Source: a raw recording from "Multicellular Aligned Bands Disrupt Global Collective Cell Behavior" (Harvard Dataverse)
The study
The authors confine primary pig aortic valve interstitial cells to circular collagen islands, nominally 400 µm across, microcontact-printed on polyacrylamide gels of about 20 kPa, and examine collective cell behaviour. Separate experiments image untreated islands daily, or islands after calcium depletion with EDTA; this file belongs to neither.

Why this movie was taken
It is one of several time-lapses of untreated islands, collected to follow cells continuously for about a day. The authors' file name calls this island 'hyperconfluent'. Cell type is inferred from the paper. Grey is phase contrast; red is the authors' overlay, inferred to be propidium iodide (dead-cell nuclei), applied at the start. Red brightness is uncalibrated and changes across the whole experiment, so fading does not show recovery or clearance. There are 50 frames, inferred to be 30 min apart (about 24.5 h), at about 1 µm per pixel; no clock or scale bar is recorded. Culture age at the start is unknown and no stimulus is recorded. The crop follows the island; black margins lie outside the camera field. Grey is divided by each frame's median. Abrupt whole-frame focus or shading changes are artefacts.

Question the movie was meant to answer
How do the arrangement, orientation and movement of cells on a crowded, confined island behave over about a day, and where is the red label?

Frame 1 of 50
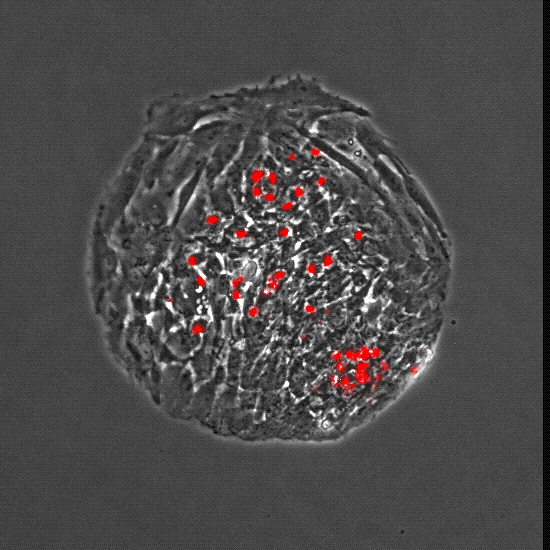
Valve interstitial cells are the fibroblast-like cells that maintain the matrix of aortic valve leaflets. In culture they often become contractile, pulling through actomyosin on their adhesions to collagen and on their neighbours. Here a printed collagen disc on a soft gel confines them: with little adhesive ground beyond it, the community can only rearrange, pile up or lose cells. In other confined spindle-cell layers, cells align along the boundary, and that order clashes with other orientations inside. The movie asks how such order, movement and death evolve over a day without an added stimulus.

The island is already full. Long spindle cells lie along the upper-right rim and broader, flatter cells occupy the left flank, while cells near the lower edge point more radially, so boundary alignment is incomplete. At the top, processes converge below a ragged, protruding margin, probably a site of concentrated tension. The interior is a dense mesh of small, phase-bright cell borders, consistent with crowding and possibly layering. Propidium iodide, if that is the label, marks membrane-compromised cells scattered through the interior and packed into a cluster near the lower-right edge, with very few along the rim. These deaths preceded filming, so their cause cannot be read here; crowding is one possibility.

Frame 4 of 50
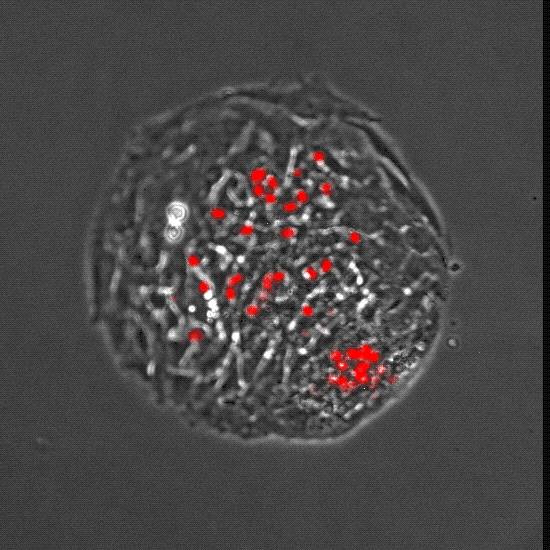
A living cell on the left side of the interior rounds up and probably divides, showing that a crowded island can still be gaining cells. A spindle-shaped cell there shortens into a bright-edged oval, then gives way about 30 min later to two touching round bodies without propidium iodide. Mitotic cells loosen adhesions and stiffen their cortex in this way. Chromosomes are not visible and the bodies look unequal, so early blebbing death remains possible; respreading would favour division.

The upper-left margin loses its projecting shoulder and follows a smoother arc, consistent with rim cells contracting and turning along the edge. Inside, most labelled nuclei keep their relative positions, including the ring of four, so the island shows no large collective rotation over about 1.5 h. One faint labelled body near the lower-right rim moves inward toward the dense cluster, perhaps carried by neighbours. The interior mesh softens with focus, so it does not show cells losing contacts.

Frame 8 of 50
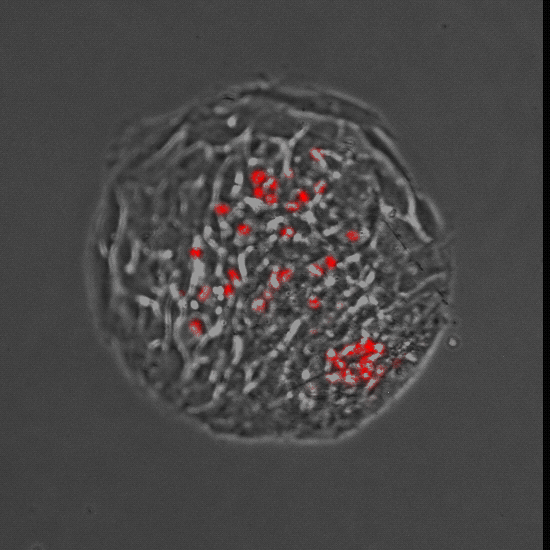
Living cells keep changing shape and turning along the rim, and they carry some of the dead nuclei with them. The rounded pair on the left is down to one body after 30 min and gone after another 30. This fits daughters flattening at different times, but no respread daughters can be followed, so detachment remains possible and division is still unproven. Another bright, irregular rounded cell appears above the ring of four labelled nuclei and is gone 30 min later, again without label: a brief division, a dying cell being shed or a loose cell drifting past.

The ragged top smooths into an arc and elongated cells branch beneath the upper rim, probably pulling on one another as they align. The upper-left shoulder returns as a thin protrusion, so its earlier loss was temporary. Several lower interior nuclei shift roughly 9–11 µm over 2 h, mostly toward the ring, while the ring moves about 3 µm and the dense cluster about 5 µm. That points to local remodelling rather than whole-island rotation. The labelled nuclei look hollow because clipped phase highlights cover the overlay; this is not dye loss.

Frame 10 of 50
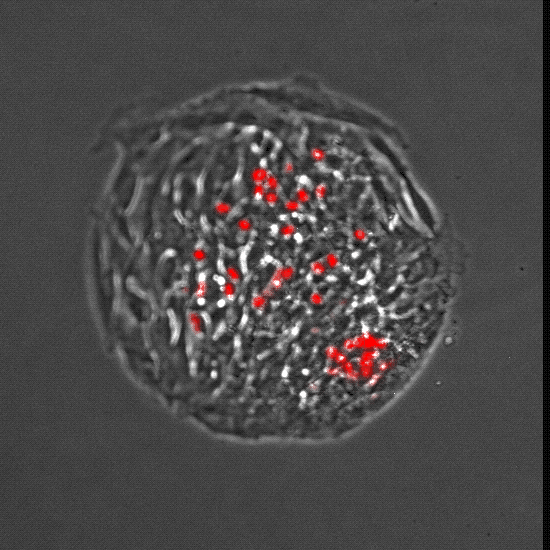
The upper rim cells keep reorganising into edge-parallel arcs, as contractile cells often do at a confined boundary. Over this hour the branched processes beneath the top margin give way to a band that follows the curve, and the forked cell at the upper right is replaced by straight, tightly bundled cells along the rim. This fits cells sharing tension along the edge, although force is not measured. The margin still probes outward: a thin process crosses the right edge and is gone 30 min later, while the upper-left shoulder spreads into a wider, thin fringe.

Inside, the ring of four labelled nuclei and the dense cluster stay put, but a labelled nucleus on the right shifts toward the rim by less than its own width. Another at the lower left goes from rounded to elongated, probably squeezed or tilted by living neighbours. Dead nuclei thus act as passive tracers of local, uncoordinated motion. No clear new death appears; the fuller nuclei reflect reduced phase clipping.

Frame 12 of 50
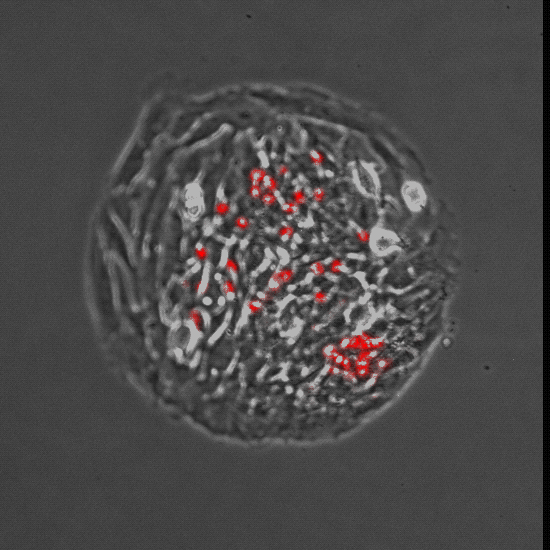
Several living cells abruptly give up their spread shape, most clearly at the upper right, where the tight rim bundle from the last note lasted only until about 30 min ago. Its spindles had begun to separate; now a compact oval cell sits at the edge, with a bright-edged lens-shaped cell and a rounded cell joined by a thin strand just inside. Two more compact, bright-edged cells appear on the left, one with stacked lobes. Adhesion loss and cortical contraction would round cells this quickly. Mitosis is plausible for some, but the clustering at the former bundle also suits tension releasing after an attachment failed; early death or shedding remains open. None shows clear propidium iodide, but their bodies are so bright that the overlay is hidden over them, so missing label is weak evidence that their membranes are intact.

At the upper left, the fringe draws into a straight edge with elongated cells roughly parallel inside it, consistent with tension shifting along the rim. The ring and dense cluster stay put, so rearrangement remains local.

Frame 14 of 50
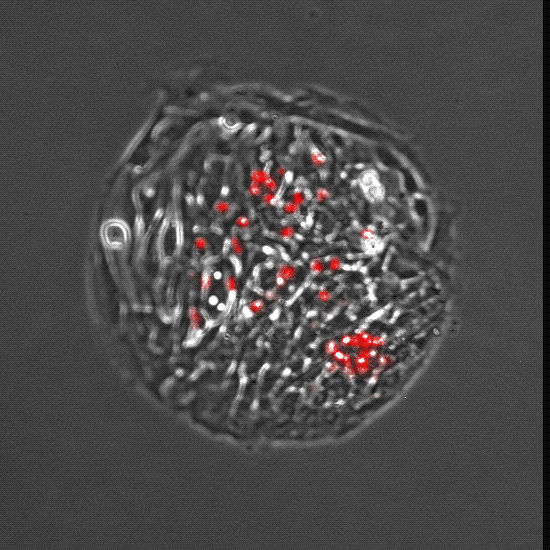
At least three living cells near the upper-right rim are probably dividing almost together, so this full island still seems to be producing cells. Within 30 min the compact edge cell, the lens-shaped cell and the rounded cell inside it each become two touching bodies of similar size, without propidium iodide. By 1 h the edge pair has flattened into elongated outlines along the rim, while the inner pairs are duller and rougher but still compact, as daughters look when they re-adhere. This favours mitosis over the tension-release explanation I raised last time, although chromosomes are not visible.

The stacked-lobe cell on the left also flattens within 30 min, fitting late division, but the compact cell below it narrows into a forked shape without an evident split. A new round cell on the left flank may be entering mitosis.

Two dead nuclei on the left are carried upward by about one to two nuclear widths while the ring and cluster stay put: neighbours still move them locally. No clear new death appears.

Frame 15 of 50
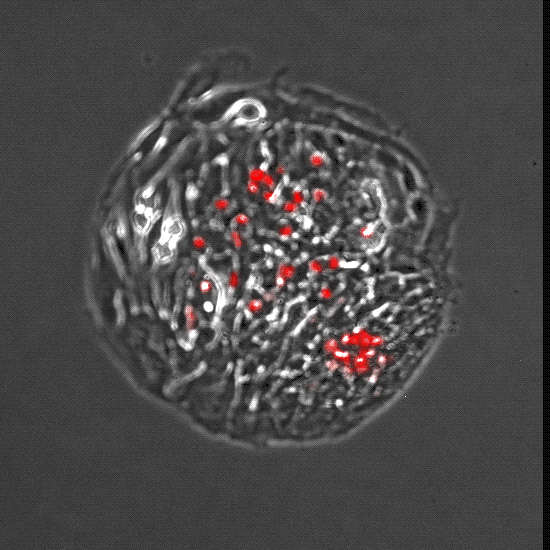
The crowded island still seems to be producing cells, and the rounding has shifted to its upper-left side. Near the upper-right rim, the two inner pairs have lost their bright compact form and spread into broad, dull outlines within 30 min. Re-adhesion of daughters explains this better than death and strengthens the case for mitosis, though the daughters' borders are hard to trace.

On the left, an eye-shaped outline gives way to two bright-edged lobes joined end to end without propidium iodide, probably a late division. A beaded neighbour is more ambiguous, since blebbing occurs both in dividing and in dying cells. The round left-flank cell is gone; it may have flattened, but no daughter pair can be assigned to it. Below the top margin, a partly rounded cell becomes a bright teardrop with a tapering tail, perhaps retracting before mitosis.

The upper-left edge curves again and sends out a thin fringe, so its straightening was temporary. Labelled nuclei largely hold position, with no clear new death.

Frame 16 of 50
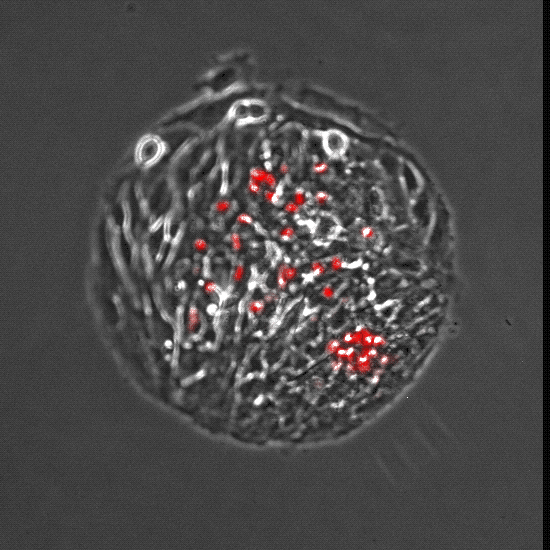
The teardrop cell beneath the top margin has probably divided: within 30 min, its single body becomes two touching compartments of similar size inside one bright outline, without propidium iodide. A late-dividing cell looks like this before its daughters re-adhere, which supports the earlier guess that its retraction led into mitosis, although chromosomes are still not visible.

The next cells to round are just inside the upper-left and upper-right rim. Both are smooth, bright-edged and unlabelled, so mitotic entry is likely but needs a split to confirm it. The dead nucleus just below the upper-right cell shifts inward by roughly half its width, perhaps pushed as that cell rounds.

On the left, the two-lobed pair loses its compact form and thin, forked cells occupy its place, consistent with daughters respreading between neighbours. The beaded cell is also gone, its fate unresolved. Above the top rim, the thin fringe retracts into a smaller, ragged protrusion. The ring and dense cluster hold position, with no clear new death.

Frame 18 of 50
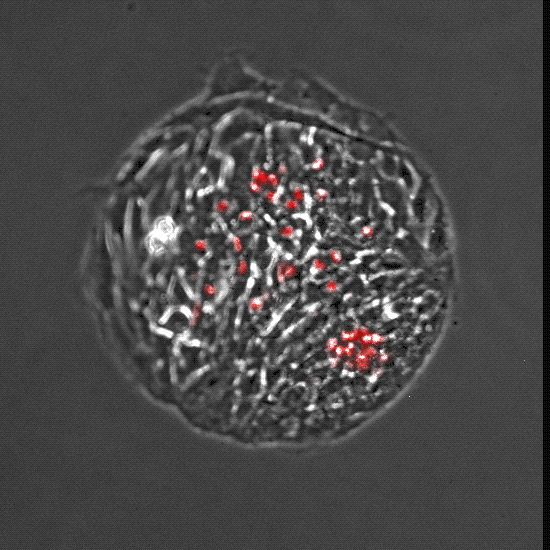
Probable division continues around the island and now reaches the interior among the dead nuclei. The rounded cell inside the upper-left rim becomes two similar touching bodies within 30 min; by 1 h elongated cells occupy the site, so the mitotic entry I suspected is supported. Daughters of the top cell also seem to flatten within 30 min. Right of centre, an irregular bright outline gives way to a round pair that is gone 30 min later, and on the left flank an oval cell becomes a two-lobed, granular body. Both fit mitosis, though the granular one could be blebbing.

The rounded upper-right cell is less certain: it yields beaded strands rather than a clean pair, perhaps respreading daughters or a fragmenting cell. None carries clear label.

Meanwhile the top protrusion respreads into a broad, pointed fringe and the left flank edges outward, perhaps as crowded rim cells probe beyond the boundary. Some interior dead nuclei shift about 10 µm while the ring and cluster stay put, so motion remains local.

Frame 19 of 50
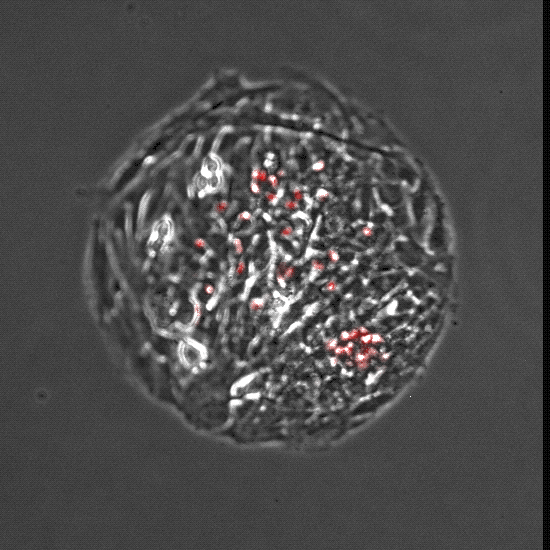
Another round of cell rounding is under way on the island's left side, but these cells look less like clean divisions than the upper-right pairs did. Inside the upper-left rim, a living cell draws up into a bright-edged body with two stacked, unequal compartments and small beads at its base. Further down the left side, forked processes give way to a long curved outline and a bright-edged oval cell, also beaded at one end. Late mitosis could produce such shapes, with the beads as cortical blebs or retracting processes, but early blebbing death remains possible.

The granular left-flank cell narrows into a teardrop with a beaded tail instead of resolving into two equal daughters, so its division remains unproven. None of the three carries clear label.

The top fringe pulls back to a blunter edge, another protrusion that rim cells fail to sustain, as expected if there is little adhesive ground outside. The ring of dead nuclei stays put. The dense cluster also seems still from one frame to the next, but since filming began it has crept about 19 µm up the island, which brings it about 14 µm nearer the centre. Slow transport by the living layer therefore underlies the faster local remodelling.

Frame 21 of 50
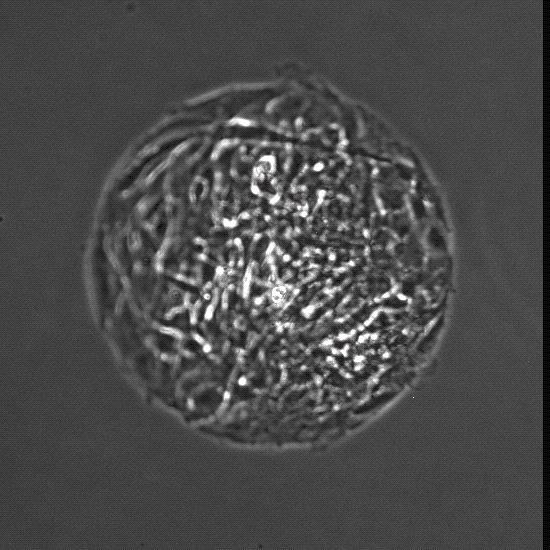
The lower-left oval cell most likely completes division: within 30 min it becomes two similar bright lobes, and by 1 h slender, elongated outlines replace them, as respreading daughters would. This makes death a weaker explanation for its earlier beads. A second cell near the lower edge draws from bright elongated lobes into rounded, dark-centred bodies tethered to the rim by a stalk; by 1 h only the stalk remains. That also suits a late division, but no daughters can be followed. The stacked upper-left cell instead collapses to small beads, so its fate stays unresolved.

Near the centre, a round, granular body appears at 30 min and is smaller but still unsplit at 1 h. A slow mitosis or a blebbing, dying cell could look this way. Another bright-edged cell rounds just above the ring of dead nuclei.

Propidium iodide signal falls everywhere together and is essentially gone by the end, while bright bodies still occupy the cluster site. Synchronous loss points to dye or display fading, not clearance, so missing label no longer argues that a cell is alive.

Upper-left rim cells draw their stepped margin into a smooth arc with parallel spindles inside, consistent with renewed edge tension. The upper-right rim has gone the other way, with much less of the edge-parallel order it began with.

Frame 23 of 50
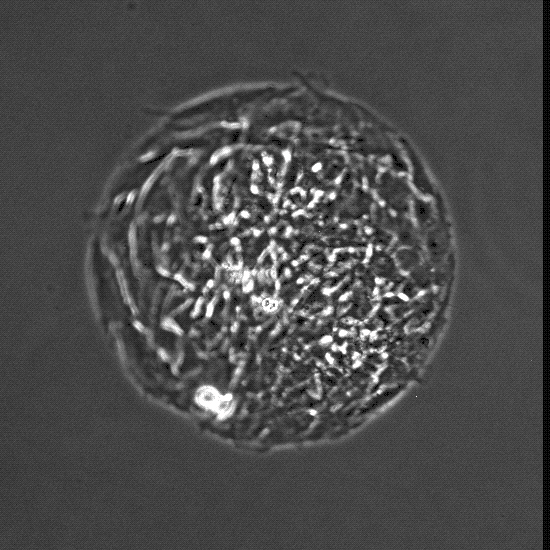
A living cell just inside the lower-left rim probably enters and nears the end of division within an hour. Its broad, curved outline gives way within 30 min to a tall, bright-edged sphere with small knobs, then to two touching round bodies. Fast rounding followed by a split fits mitosis. The second body is smaller or partly hidden, however, so extrusion or early blebbing death remains possible until daughters respread.

Near the centre, the granular round body drifts slightly and gets smaller and more speckled without splitting. A shrinking, dying cell now explains it better than slow mitosis, though the faded propidium iodide cannot test this. The rounded cell above the former ring breaks into scattered bright beads with no clear daughter pair, so its fate is unresolved.

Left-flank cells link into longer arcs parallel to the rim, as tension-bearing cells often do along a boundary, and most of the top fringe draws in. A thin process still probes outward at the upper left. The interior has its own order: spindles toward the lower right share a diagonal axis roughly parallel to the rim nearest them, as they have since the start, while the cells around the former ring show no clear common axis.

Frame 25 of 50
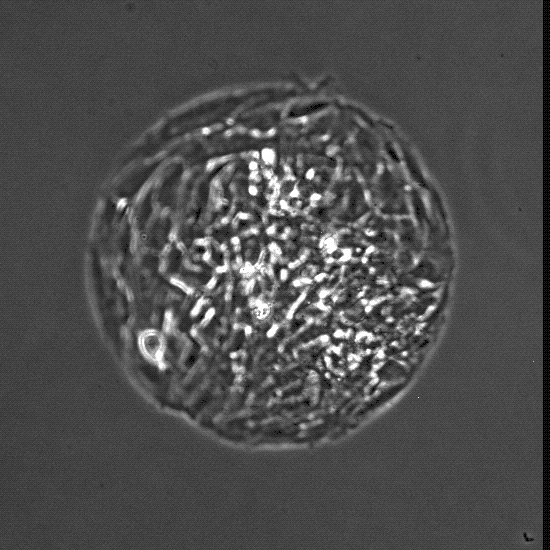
The crowded left flank keeps cycling cells between spread and rounded states. The two-bodied cell near the lower-left rim is gone within 30 min, leaving only dull, flat outlines at its site. This fits daughters re-adhering, but none can be traced, so division stays likely rather than proven and detachment is still possible. Farther up that flank, an angular cell contracts into a compact teardrop. By 1 h a larger, bright-edged round cell with a short tail lies nearby, probably detaching for mitosis, though it may not be the same cell.

Near the centre, the granular body persists about 2.5 h after it appeared, drifting slightly without splitting. That favours a dying cell over mitosis, although its broader fringe at 30 min argues against steady shrinkage. A second granular body appears right of centre, its fate unknown.

The upper-left probe retracts. Upper-right rim spindles show no lasting gain in order: their edge-parallel bias is still only about half of what it was at the start, so boundary alignment has not been restored there. Inside, spindles toward the lower right keep their shared diagonal axis, so the interior holds a local alignment domain.

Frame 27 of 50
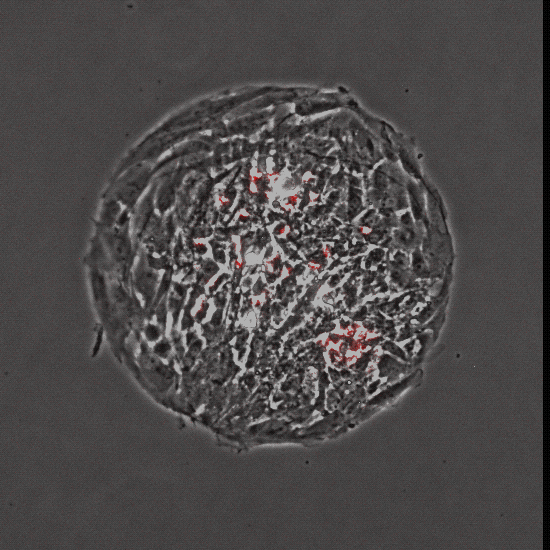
The round cell on the left flank most likely divides, the best-traced division on that side so far. The tailed sphere becomes two similar touching bodies within 30 min. By 1 h, flatter cells with dark centres lie side by side at the site, as re-adhering daughters would.

The granular body near the centre is still unsplit about 3.5 h after it appeared, so death remains likelier than a normal mitosis. A hazy, bright mass grows within the ring of dead nuclei, perhaps a rounded cell above the layer.

Propidium iodide signal returns in a single step in the ring, the cluster and the scattered nuclei, together with a change in image tone and sharpness; other untreated islands lost and regained it at the same frames. The gap was therefore in recording or display, and the dead cells were there throughout.

Rim cells pull the forked top process into a blunt tip, but the lower edge turns ragged. Spindles between the centre and the cluster share a diagonal axis, unlike the steeper cells to their left, so neighbouring groups form local alignment domains.

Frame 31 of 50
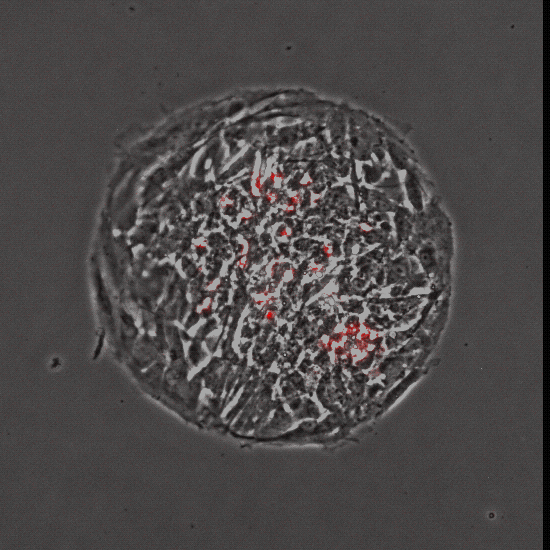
A cell near the centre has probably just died. A rounded, granular body just below the centre, probably the one I suspected was dying, shows a faint labelled outline after 1 h, a labelled interior by 1.5 h and a compact, intensely labelled nucleus at 2 h. Its label rises relative to neighbouring dead nuclei, so global display changes do not explain it. This fits late membrane rupture exposing DNA to propidium iodide, although an older dead nucleus close by complicates the tracking.

The hazy mass within the ring persists for 1.5 h, then disappears while the labelled nuclei stay put. A hollow-looking body near the top also shifts inward and is lost. Both could be loose cells shed from above the layer. A rounded cell at the upper right is replaced by branched processes, with no clear daughters.

Rim cells smooth the blunt top tip and ragged lower edge into arcs, consistent with edge tension. Spindles just inside the lower-left edge remain steeply angled to it, so circumferential alignment is incomplete.

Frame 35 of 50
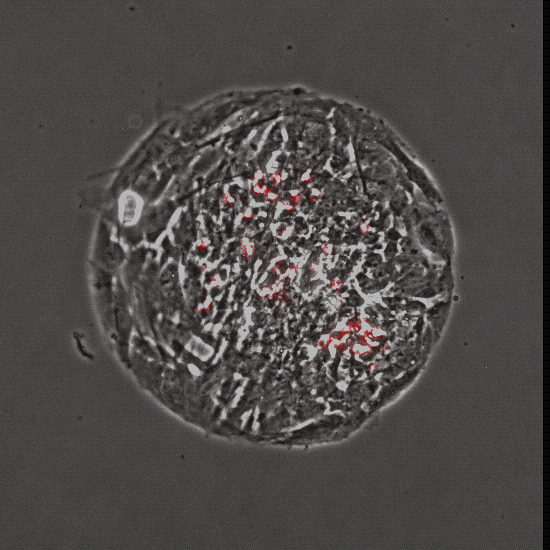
Cell breakdown and probable renewal now run side by side: a dead nucleus in the interior loses its form while living cells on the left flank round up. The compact nucleus that became strongly labelled below the centre loses its outline within 30 min. A diffuse labelled patch lies just above its site and persists, while neighbouring nuclei keep their shape, so focus alone is a poor explanation. The dead nucleus probably swelled or released its chromatin, although displacement against older dead nuclei could look similar. Right of centre, a labelled nucleus comes clearly into view by 1 h. This is not a new death: a nucleus labelled since the start had been carried to that spot by about 9.5 h, and bright cell borders hid it until now.

On the upper-left flank, a curved, spread cell becomes a large bright-edged oval within the last 30 min. A compact, blocky cell forms at the lower left. Mitotic rounding is likely for the oval, whose darker centre could be condensed chromosomes, but neither has split.

The ring and dense cluster show no whole-island rotation. At the upper right, one long spindle still follows the rim, but broad, flat cells with visible nuclei now occupy much of the right flank where spindles were bundled. Spindles at the lower left remain steeply angled.

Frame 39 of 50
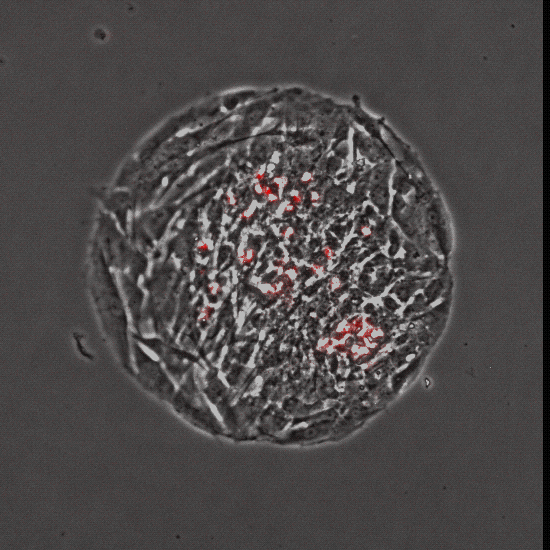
Cells that rounded on the left flank spread again and rejoin the layer, and alignment along the left rim strengthens. The upper-left oval is gone within 30 min, leaving flat cells with dark, nucleus-like centres and a process reaching past the edge, which later partly draws back. Fast re-adhesion after mitosis fits, but no two-body stage appears, so the cell could have respread undivided. The blocky lower-left cell first looks lobed, then flattens over about 1.5 h; its division is also unproven.

By the end, upper-left spindles form nested arcs along the rim. Some lower-left rim cells now run along the edge too, updating my view of that region as steeply angled. Spindles deeper inside still slant across them, so the two orientations meet sharply, probably as neighbouring alignment domains. The upper-right flank does not share this recovery: its broad, flat cells leave little edge-parallel order.

The diffuse patch below the centre persists for these 2 h, favouring ruptured or swollen chromatin over a focus effect. The old labelled nucleus right of centre stays visible; ring and cluster shift little, with no clear new death.

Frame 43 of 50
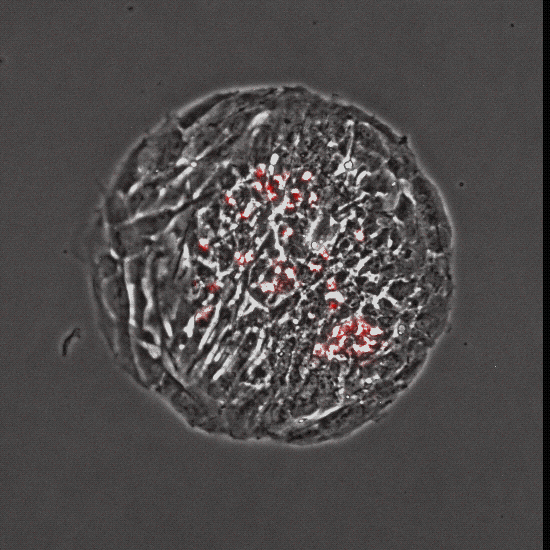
Death probably claims another interior cell while living spindles keep sorting into local alignment domains. Between the centre and the dense cluster, a compact labelled nucleus absent for the first hour appears at 1.5 h and is stronger at 2 h, beside a bright, unlabelled body. No highlight covered its site beforehand and the old nucleus just above it keeps its place, so new membrane rupture fits better than a display change, although a nucleus uncovered from below is possible. Just right of centre, an elongated, hazy body appears at 1.5 h and then carries small beads at one end; it may be rounding or blebbing, with no split or clear label yet. Toward the right flank, another cell rounds into a bright, tailed body at 30 min and is gone by 1 h without a visible pair.

On the left flank, spindles draw into tall bundles along the rim and the outward process retracts, while slanted spindles inside stay parallel to one another. At the upper left, however, broad cells and spindles angled inward interrupt the nested arcs, so that boundary order was temporary. A spindle also forms along the lower rim. Ring and cluster still show no whole-island rotation.

